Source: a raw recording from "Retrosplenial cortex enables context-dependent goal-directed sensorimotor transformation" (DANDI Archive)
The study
Thirsty head-fixed mice learn to lick for water within 1 s of a brief (3 ms) deflection of one whisker, but only while one of two background noises plays; licking after a tone is always rewarded. The authors ask how context changes the flow of cortical activity from sensation to movement.

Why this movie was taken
It is one of many recordings, a calcium-insensitive control for the calcium-imaging sessions, not chosen for what it shows. Awake mouse PB191 (female, P64) carries GFP (line inferred), so brightness changes reflect blood, movement or stray light, not calcium. One panel shows left dorsal cortex through the cleared skull; single cells are not resolved. Anterior is right, lateral up, midline along the bottom; the top right corner is outside the brain and can flicker with movement. Grey is dF/F minus each pixel's 25th percentile in the clip, -3.3% (black) to +3.5% (white), lightly smoothed, without haemodynamic, motion or bleaching correction. 200 frames, 0.15 s apart (15 raw frames averaged), cover 0 to 29.85 s. Pink noise (whisker rewarded) plays; whisker deflection at 2.9 s, first lick about 3.9 s, water; no-stimulus trial at 13.5 s, no lick response. Other movements are not listed.

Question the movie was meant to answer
Without a calcium signal, does brightness change around the stimulus, licking or other times, and if so where and when?

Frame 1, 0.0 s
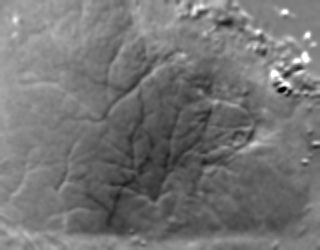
The system is the left dorsal cortex of an awake, thirsty mouse, with GFP-bearing tissue lying beneath a branching network of surface vessels. When whisker cortex and then the frontal and motor areas become active, neurons and astrocytes signal to arterioles to dilate, and blood volume and oxygenation change over the next second or so. Haemoglobin absorbs both the excitation light and GFP's emission, so more blood generally dims the signal. Because GFP does not sense calcium, this animal shows what blood flow and brain movement alone add to a trial in which a whisker deflection leads to licking and water.

The mouse is now 2.9 s before the deflection, with the rewarded pink noise playing. The cortex is not at a uniform baseline: medial central cortex and the vessels converging toward the midline are darker than the posterior and lateral cortex, with another dim patch in anterior medial cortex. Blood volume there is probably already raised, perhaps after earlier movement or arousal. Many vessels carry paired dark and bright edges, as expected if the brain sits slightly displaced from its usual position in the clip, so some of this contrast reflects movement rather than vessel diameter.

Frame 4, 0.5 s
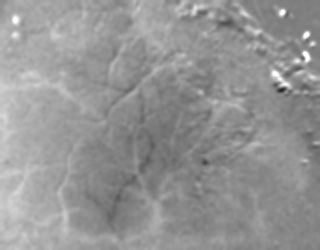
The cortex is coming out of its dim state more than two seconds before the whisker deflection, so neither the stimulus nor the rewarded lick can be driving this change. Tissue brightens by about 1% over half a second, and the dim medial central and anterior medial patches rise with the rest. Relaxation of dilated arteries would do this by removing haemoglobin, but the vessel that should then brighten most does not: the thin branching tree beside the midline fork, darkest at the start, still stands darker than its surroundings.

The vessels that turn brighter than the tissue are instead several posterior branches and the forked trunk running to the midline, probably draining veins. Veins losing blood while an artery stays full fits a pressure change with movement better than arterial relaxation, and raised medial blood volume may persist. Paired edges weaken, partly return, then weaken again as the tissue keeps brightening, so small brain movements are probably superimposed, and a shift in depth could also contribute to the broad brightening.

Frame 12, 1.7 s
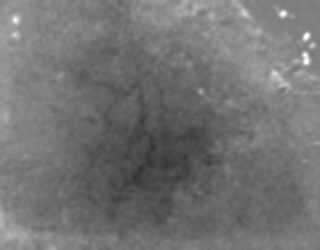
Blood is probably refilling much of the cortex more than a second before the whisker deflection, so this is spontaneous or movement-related rather than evoked by the stimulus or lick. The brain first settles: paired vessel edges and the frontal relief fade by about 0.9 s while most tissue stays bright. From about 1.0 s the medial, whisker and tongue/jaw territories dim together by roughly 1.5%, sparing much of the posterior and far lateral margins. Medial central cortex ends darkest because it started darker.

The thin branching tree, already dark at 0.5 s, dims in step with the tissue around it rather than ahead of it, remaining about 0.4% darker. Its persistence after the displacement edges fade suggests a dilated pial artery, but nothing here shows dilation starting in this vessel and spreading. In other work, running dilates pial arterioles of limb cortex about 0.6 s after onset [PMC7556878], so the earlier shift may mark an unlisted movement that triggered filling. Release of pressure or a return in depth could equally dim so much cortex at once.

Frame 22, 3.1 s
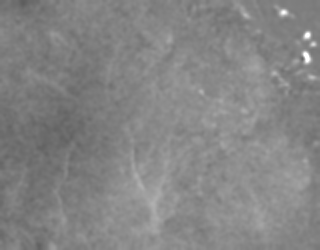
Blood contrast passes from the branching artery to a draining vein, and the central cortex loses most of its dimness before the whisker deflection. The tree's darkness fades over about 0.7 s, from 1.5 to 2.2 s, while a fork converging toward the midline, probably a vein, stands dark at 2.0 s and again at 2.4 s before fading by 2.9 s. Artery first, vein later is the order expected when an arterial inflow drains. The abrupt brightening across the cortex at 2.1 s, about 0.7% in one 0.15 s step, is too quick for vessel relaxation, so pressure or brain displacement probably adds to it.

About 0.2 s after the deflection, the fork turns bright, along with posterior medial branches and, by about 0.4%, much of the surrounding cortex. Veins holding less blood could explain this, but bright spots at the posterior lateral margin vanish together, pointing to movement too. It is early for neurovascular dilation, which would dim GFP, and whisker cortex brightens no more than its neighbours.

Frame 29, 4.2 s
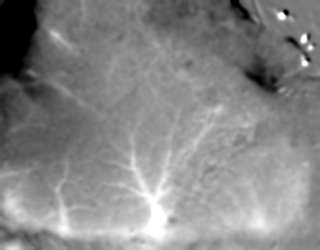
The mouse probably begins moving just before its first lick, and this shifts the brain and its venous blood together. The fork brightening seen at 3.1 s was brief, gone by 3.3 s. At about 3.6 s, 0.7 s after the deflection and 0.3 s before the first lick, the forked vein and its side branches turn bright together, along with medial cortex, while the lateral margins darken. By 4.2 s the trunk near the midline is brightest.

Dilation in response to activity should dim GFP, so this is the wrong sign, and whisker cortex shows no separate focus. One guess is that postural effort raises intracranial pressure and presses the brain against the skull, squeezing blood from surface veins; in other work, abdominal contraction moves the mouse brain. The paired edges appearing in anterior cortex support displacement. The posterior lateral darkness is too sharp-edged for blood flow, so shadowing, perhaps by an ear or skin, is likelier.

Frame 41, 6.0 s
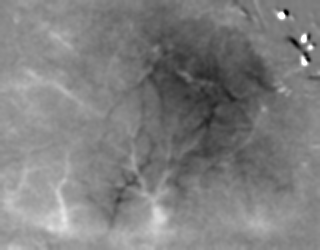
Arterial dilation is now probably filling the tongue and jaw sensorimotor cortex with blood, dimming GFP with the place, sign and delay expected after licking. Most posterior and medial cortex first brightens progressively, whisker cortex by about 2% up to 5.1 s, but so do retrosplenial and medial areas, so this is not a whisker focus. Tongue/jaw cortex stops brightening by about 4.4 s, falls from 5.1 s and is the darkest territory by 6.0 s, 2.1 s after the first lick. Fine dark branches appear in it from about 5.4 s. A second dark tree, likely arterial, strengthens from about 5.1 s beside the still-bright forked vein. Opposite signs in neighbouring vessels are hard to explain by a uniform light or depth change.

Licking, orofacial sensation and reward could all drive this, and arousal or body movement could add to it; one trial cannot separate them. The anterior displacement edges fade as the dark vessels strengthen, favouring blood, though licking itself moves the brain [PMC12119086]. The posterior lateral darkness mostly clears by 4.5 s, supporting a passing shadow.

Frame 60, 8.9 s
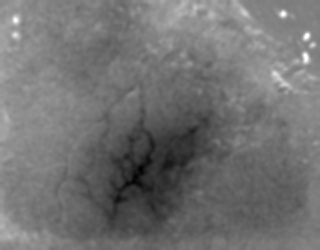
The medial central cortex is probably receiving a second arterial blood inflow, in a different place from the tongue/jaw response. That response deepens to its darkest at 6.15 s, in the same step that the forked vein loses most of its brightness and the lateral shadows vanish; it then stays about 1% below baseline until 7.1 s and is gone by 7.7 s. The brain meanwhile shifts and stays displaced from about 6.8 to 8.1 s, with paired edges along vessels, and the whole cortex brightens by about 1.6% between 7.2 and 8.1 s, whisker cortex by 2%, with posterior veins standing bright. An unlisted movement emptying blood, or a depth change, probably explains this.

From about 7.8 s, still in bright tissue, the branching tree beside the forked vein darkens progressively. By 8.9 s it and the surrounding cortex are much darker, by about 2.5 to 3%, with a second dark strip anterior to it. Deepening as displacement edges fade favours dilation over unmasking. Delayed licking effects remain possible, but the place roughly fits limb sensorimotor cortex, whose arteries dilate during running in other work [PMC7556878], so body movement is a reasonable guess.

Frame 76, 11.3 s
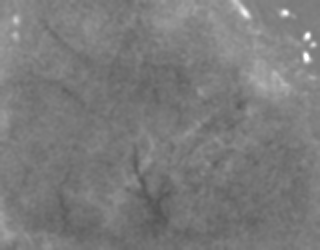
The inflow is passing through the medial cortex in the order blood travels: artery, tissue, vein. At 9.3 s the arterial tree blurs into darker surrounding tissue, as if the capillary bed is filling, while the trunk of the forked vein begins to show. By 9.6 s the tree has nearly gone and the tissue is clearing; by 10.5 s the fork stands out sharply in recovered tissue, joined by thin, probably venous branches posteriorly, before weakening by 11.3 s. Either more venous volume or altered oxygenation could darken these veins.

Faint brightness along part of the former tree at 11.3 s may mean the artery has narrowed again. Anterior paired edges at 9.6 s show that movement overlaps the fast clearing, but it would not readily produce this ordered handover. A similar passage of contrast from the tree to the fork appeared from 1.5 to 2.0 s. No listed stimulus or lick falls here, so an unlisted movement or arousal is the likelier driver.

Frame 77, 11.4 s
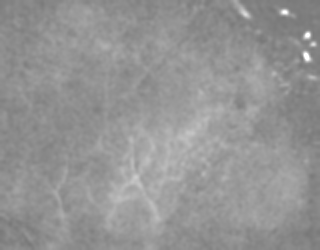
The mouse has probably just made an unlisted movement that abruptly pushed blood out of the surface veins and shifted the brain slightly. Within a single 0.15 s step, the trunk and posterior limb of the forked vein and the thin posterior medial branch switch from dark to bright, and most of the surrounding cortex brightens by about 0.8%. The fine branches crossing the fork belong to the arterial tree; they were already faintly bright at 11.3 s and hardly change against the tissue, so the reversal is specific to veins. This is too fast for the arteriolar relaxation and drainage seen from 9.3 to 10.5 s, so a pressure change or displacement is more likely.

The bright upper trunk lies slightly posterior to its dark counterpart, so displacement supplies part of the reversal, although the near-uniform brightening of several veins still suits emptying. Bright spots at the posterior lateral margin vanish as they did at 3.1 s. The event falls 2.1 s before the no-stimulus trial marker and far from the listed lick, so this pattern needs no whisker deflection, which weakens any sensory reading of 3.1 s.

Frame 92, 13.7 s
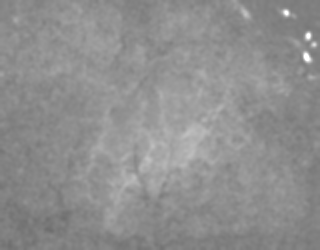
The cortex goes through a brief, widespread dimming that begins and starts to lift before the no-stimulus marker at 13.5 s, so it is most likely linked to movement. The forked vein loses its bright contrast by 11.7 s as brief displacement edges come and go, while the tissue stays bright until about 12.2 s. Anterior and lateral edges return at 12.6 s as central lateral cortex dims, and the vein's trunk flickers bright with them. By 12.9 s most of the cortex is dark and the trunk is dark again; much of the tissue recovers by 13.7 s.

The neighbouring tree, probably arterial, stays brighter than the tissue throughout, which fits a narrowed artery and argues against the artery-first inflow seen at 8.9 s. Venous refilling after the emptying at 11.4 s, or a depth shift, explains such rapid dimming better. A dark streak along a lateral vessel outlasts the strongest edges, so local blood may contribute there.

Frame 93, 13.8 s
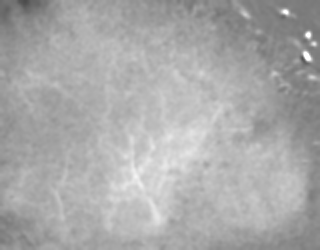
The mouse has probably moved again, pushing blood out of the surface veins and shifting the brain, only about 0.3 s after the no-stimulus marker. Within one 0.15 s step, the forked vein's dark trunk turns bright along most of its length and the thin posterior medial branch lights up with it, while most of the cortex brightens. This is too fast, and of the wrong sign, for arteriolar dilation, and it repeats the abrupt reversal at 11.4 s.

The bright trunk again sits slightly posterior to its dark counterpart, and sharp displacement edges return at the anterior lateral margin, so tissue shift contributes to the contrast. The posterior lateral corner darkens as it did at 4.2 s, probably from shadowing by the ear or skin during the movement. With neither whisker deflection nor lick response here, the timing after the marker may be coincidence, and the bright-vein pattern around 3.6 to 4.2 s looks more like general body movement than anything specific to sensation or licking.

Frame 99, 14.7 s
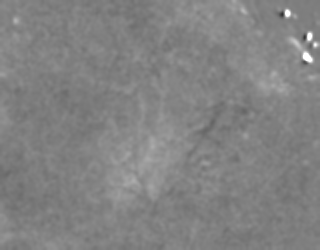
The brain has largely settled after the 13.8 s movement, and a small vessel change may be starting near the tongue/jaw cortex. The forked vein and thin posterior branch lose their brightness within about 0.3 s as the displacement edges vanish, which fits a brief squeeze or shift being released. Most of the cortex dims quickly by 14.1 s and then more slowly, so venous refilling or a return in depth could explain the fast part.

From about 14.4 s, a thin anterior vessel darkens progressively, and by 14.7 s, 0.9 s after the movement, it stands out with a side branch. Its gradual onset with few paired edges could mean local dilation, but the tissue around it dims no more than the rest of the cortex, so an inflow is not established and a small shift remains possible. The arterial tree beside the fork instead stays brighter than its surroundings until about 14.4 s and then blurs into a bright medial patch, so the arteries are not dilating in unison. With no lick response here, whatever is changing this vessel does not need licking or reward.

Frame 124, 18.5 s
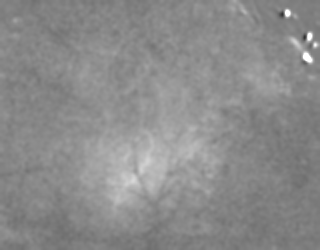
The medial cortex is probably holding little arterial blood while its veins carry more or less-oxygenated blood, roughly the reverse of the inflow seen at 8.9 s. By 15.3 s the dark anterior vessel has nearly gone without local dimming, so any dilation at 14.7 s was brief. The uniformly black moment at 15.0 s extends beyond the brain and is a light or camera dropout, not a blood change.

Tissue brightness then rises and falls by about half a percent, and from 17.1 s the forked vein darkens along with oblique streaks in posterior lateral cortex, probably also venous. By 17.9 s a fine tree reaching into lateral central cortex stands out bright, which fits narrowed pial arteries; opposite signs in the two vessel types argue against simple displacement. At 18.0 s the brain shifts, with paired edges across many vessels, and by 18.2 s the whole cortex is brighter and the fork has briefly lost its darkness, most clearly near its stem, as in a milder squeeze of the veins. By 18.5 s this has passed: the fork is dark again within bright medial cortex, and the lateral tree has faded. No listed stimulus or lick explains it.

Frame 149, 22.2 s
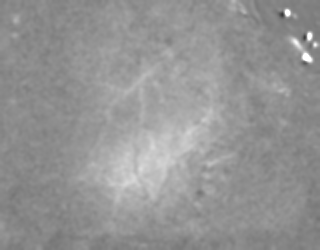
The medial cortex probably loses more blood as a large unlisted movement begins, then stays at that level after it ends. At 19.1 s paired edges appear along vessels across the cortex and medial cortex brightens by about 1%. By 19.6 s many vessels stand bright, while the posterior lateral corner and anterior lateral margin turn black, too sharply for blood flow, so ear or skin shadowing is likelier. The shadows and bright vessels clear by 20.4 s, well after any listed event, but the medial brightness remains to 22.2 s.

As the brain settles, posterior cortex brightens slightly and anterior cortex fluctuates by only about 0.4%, with faint dark lines that change position by 21.6 s, so small shifts are likelier than an inflow. The tongue/jaw dimming that followed licking at 6.0 s does not recur, nor does the medial inflow of 8.9 s, so movement does not reliably produce either. By 22.2 s a bright band runs anteriorly from the medial cortex. A tree in lateral central cortex is bright again by 21.0 s, suggesting narrowed arteries as at 17.9 s, while the fork's posterior limb stays dark.

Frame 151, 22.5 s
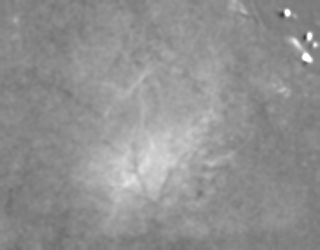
The cortex barely changes, so this is a quiet moment in which the medial cortex stays low in blood. By 22.5 s, within one 0.15 s step, both limbs of the forked vein look slightly darker, with faint dark side branches posterior to it and oblique streaks in posterior lateral cortex. The change is only about 0.1%, a third of the sudden reversals at 11.4 and 13.8 s and little more than the vein's usual jitter, so slight venous refilling is possible but not established. A change in intracranial pressure with posture or breathing is one guess.

The medial tissue stays bright and the lateral tree, though fainter, is still brighter than its surroundings, so arterial inflow is not an obvious cause. This keeps the opposite signs of artery and vein seen at 17.9 s. Strong paired edges are absent, but the anterior bright band breaks up in the same step, so a small shift probably contributes. No listed event falls here.

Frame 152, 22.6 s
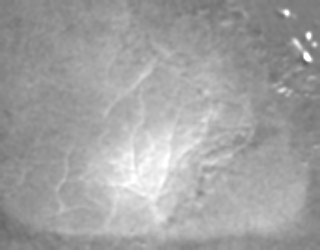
The mouse has probably begun another unlisted movement that shifts the brain and may press blood out of some surface vessels. Within one 0.15 s step most of the cortex brightens, medial cortex by about 1%, and the posterior medial branch and the fork's stem toward the midline turn bright, changes far too fast for arteriolar constriction and venous drainage. No listed event is near.

Both limbs of the forked vein now carry a bright line with a dark line still beside it, the bright one displaced to one side of where the dark limb lay. Relief-like edges also surround anterior medial vessels and the anterior lateral margin. Displacement therefore explains much of the limbs' apparent reversal, more than at 11.4 and 13.8 s, when the trunk and posterior limb brightened with less dark remaining. Emptying remains plausible for the stem and posterior branch. The lateral tree, probably arterial, also brightens, and so broad a rise suits pressure on the whole surface or a depth shift better than vessel-specific control.

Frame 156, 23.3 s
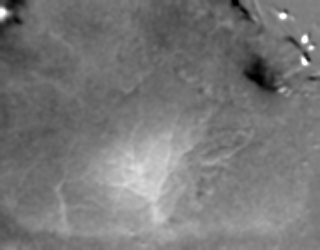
The mouse is probably still in the movement that began at 22.6 s, now large enough to bring the ear or skin over the edge of the cortex. The posterior lateral corner and a patch at the anterior lateral margin start darkening at 22.8 s and are black by 22.9 s, too fast and too dark for blood flow. This repeats 19.6 s and supports the movement reading at 22.6 s. The posterior shadow then shrinks while the anterior one persists, so the posture is still changing.

The squeeze on the surface vessels seems to ease unevenly. The bright lateral vessels fade from 22.8 s and lateral and posterior cortex dims progressively to 23.3 s, whereas medial cortex and the fork's stem stay bright, though weaker. Returning blood could explain the dimming, but no dark vessel leads it, so arterial inflow is unsupported, and spreading shadow or a depth shift is as likely. Anterior relief edges persist, so the brain has not settled. No listed event is near.

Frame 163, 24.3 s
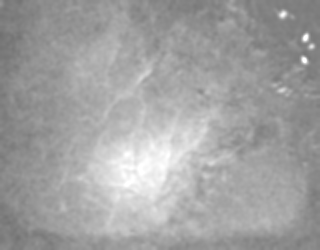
The cortex as a whole rebounds as the movement ends, and the medial cortex stays low in blood without clearly losing more. The shadow at the anterior lateral margin clears almost entirely by 23.7 s, and lateral cortex brightens as it goes, whisker cortex by nearly 2% and medial cortex by about 1%. A rise that is larger outside the medial cortex favours the end of shadowing or a depth change over local arterial narrowing.

The squeeze on the veins seems to lift first. By 23.6 s the posterior medial branch and the fork's stem lose their brightness, and thin dark limbs reappear within bright medial tissue. From 23.7 s the lateral tree, probably arterial, looks brighter again, as at 17.9 and 21.0 s, while the tree beside the fork keeps the same bright contrast throughout. The arteries are therefore probably still narrowed rather than narrowing further. Medial brightness returns only to about its level at 22.6 s. Anterior relief edges remain and the fork's dark limbs become patchy, so a lasting shift may contribute. Again, no medial inflow follows this movement, and no listed event is near.

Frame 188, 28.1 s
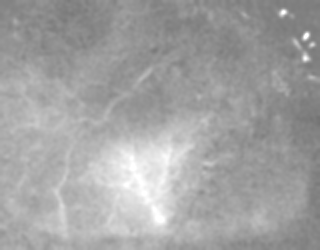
The medial cortex probably stays low in blood while the mouse makes two more movements that squeeze the surface vessels. Lateral, posterior and medial cortex all dim by 24.9 s, but medial cortex remains the brightest territory across the changing postures, which favours a sustained blood-volume change, although lasting displacement or drift remains possible. The tree beside the fork keeps its bright contrast, so medial arterial inflow still does not return.

From 26.1 s both fork limbs and the posterior medial branch brighten, with relief edges in anterior cortex, and reach a peak by 26.4 s, when both lateral margins turn black as they did at 19.6 and 22.9 s. That shared shadow makes a repeated posture likely. The shadows and most vessel brightness are gone by 26.9 s. The second episode peaks at 27.8 s, when paired edges appear and nearly all vessels stand bright; at 28.1 s the fork's trunk, stem and posterior branch are still bright, mostly without strong edges, favouring venous emptying.

Posterior cortex brightens from 26.9 s, and a fine bright network emerges there by 28.1 s as lateral central cortex dims again. Blood may be leaving posterior vessels, but a tilt could produce these opposite changes. No listed event is near.

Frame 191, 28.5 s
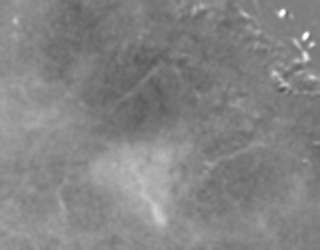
Arterial blood is probably returning to the medial cortex for the first time since about 10 s, while the surface vein stays bright. Medial brightness falls at every step, by about 1.5% between 28.1 and 28.5 s, and the arterial tree beside the fork loses its bright contrast faster than the tissue around it, vanishing by 28.4 s and turning slightly darker than its surroundings by 28.5 s. Dimming concentrated on that tree's territory suits renewed dilation better than refilling of veins, because the fork's trunk and stem remain clearly brighter than the tissue.

Lateral central cortex, including whisker cortex, darkens at the same time by over 1%, so part of the change is cortex-wide and may be release of pressure or a depth change. The posterior medial branch and posterior network fade too. Displacement edges growing at the anterior lateral margin from 28.4 s, with a bright line appearing along an anterior medial vessel, show that movement contributes. Some medial brightness remains, so the filling is partial. No listed event is near.

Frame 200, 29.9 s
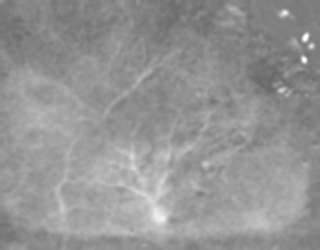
The medial cortex keeps its regained arterial blood while another large unlisted movement empties the surface veins. By 28.8 s the arterial tree beside the fork stands darker than its surroundings, with dark spots between the fork's bright limbs, and it stays so to the end. From 28.9 s the fork's limbs, its venous side branches and the posterior medial branch brighten, peaking around 29.3 to 29.4 s when posterior lateral streaks join them. Dark artery beside bright vein repeats 6.0 s, and opposite signs argue against a uniform depth or light change, favouring arterial filling with venous emptying. A lateral vessel also brightens, so pressure or displacement adds to the pattern.

Shadows, probably of the ear or skin, blacken both lateral margins at 29.4 s and mostly clear by 29.9 s, yet the veins stay bright, so shadowing does not explain them. Lateral central cortex largely recovers from its dimming, whereas the medial territory remains about 1% below its level at 28.1 s, which again points to local blood. A strip along the midline darkens; blood moving into the sagittal sinus is one guess, but anterior medial relief edges show displacement too. With no listed event near, calcium-independent signals clearly do not require the whisker stimulus or the listed lick.

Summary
Haemoglobin absorbs GFP's excitation and emission light, so in dorsal cortex carrying calcium-insensitive GFP, blood filling dims the signal and emptying brightens it. Brain displacement adds paired vessel edges. The cortex never reached a quiet baseline: it brightened by 0.5 s and dimmed broadly by 1.7 s, before any stimulus. Around the first lick, midline-draining veins brightened (from 3.6 s), then most posterior and medial cortex brightened to 5.1 s. Tongue/jaw cortex then dimmed, with dark vessels, to a minimum at 6.0-6.2 s, probably from arterial dilation. The whole cortex brightened with an unlisted movement (7.2-8.1 s). A medial inflow followed at 8.4-8.9 s, and contrast passed from artery to tissue to vein by 10.5 s. At 11.4 and 13.8 s veins reversed from dark to bright within 0.15 s, probably because movement changed pressure or brain position; a similar step at 22.6 s was largely displacement. Sharp shadows at the cortical margins (around 4.2, 19.6, 22.9, 26.4 and 29.4 s) support movement. From about 17 to 28 s medial cortex was often bright with a bright arterial tree, suggesting low blood volume; from 28.2 s the tree darkened again beside bright veins.

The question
Brightness clearly changes without a calcium signal, by up to about 2-3%. Whisker cortex shows no distinct focus after the deflection: its 2% rise to 5.1 s is shared by medial and retrosplenial cortex and recurs at 7.8 s without a stimulus. Around licking, medial veins brighten from 3.6 s and tongue/jaw cortex dims from 5.1 s, about 2% below its pre-stimulus level at 6.0-6.2 s. Another recording of this mouse repeats both steps around two rewarded licks after a tone, so they do not need the whisker deflection. Comparable changes occur before the stimulus (0.5-1.7 s), near the no-stimulus marker (12.6-13.8 s) and far from listed events (8.9, 22.6, 28.5 s). The movie therefore answers whether, where and when brightness changes, but only partly what causes it. Without movement records it cannot separate licking from reward or arousal, or blood from displacement. The black moment at 15.0 s is a dropout.

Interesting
1. At 6.0 s, and again from 28.8 s, a dark tree lies beside the bright forked vein. Arterial filling alongside venous emptying or higher venous oxygenation could explain this. In other work, running first lowers haemoglobin in large draining veins before cortical blood rises [PMC11931294]. I am moderately confident of a vascular cause, less so of vessel identities. Two-wavelength reflectance imaging, with two-photon imaging of labelled plasma to measure diameter and flow direction, would test it.

2. Surface veins reverse within 0.15 s at 11.4 and 13.8 s. Postural effort may press blood from them. The reversals are clear, but emptying is uncertain because the brain also shifts. Body video, abdominal EMG, intracranial pressure and depth-resolved two-photon imaging could separate pressure from displacement.

3. Medial inflow follows apparent movement at 8.9 s and probably 28.5 s, but not after movements between about 11 and 26 s, when medial cortex often stays bright. Arousal, movement type or existing vascular tone may gate the response. Confidence is low, since drift or lasting displacement could contribute. Many trials with pupil, limb and respiration tracking, plus motion correction, would test whether the difference repeats.

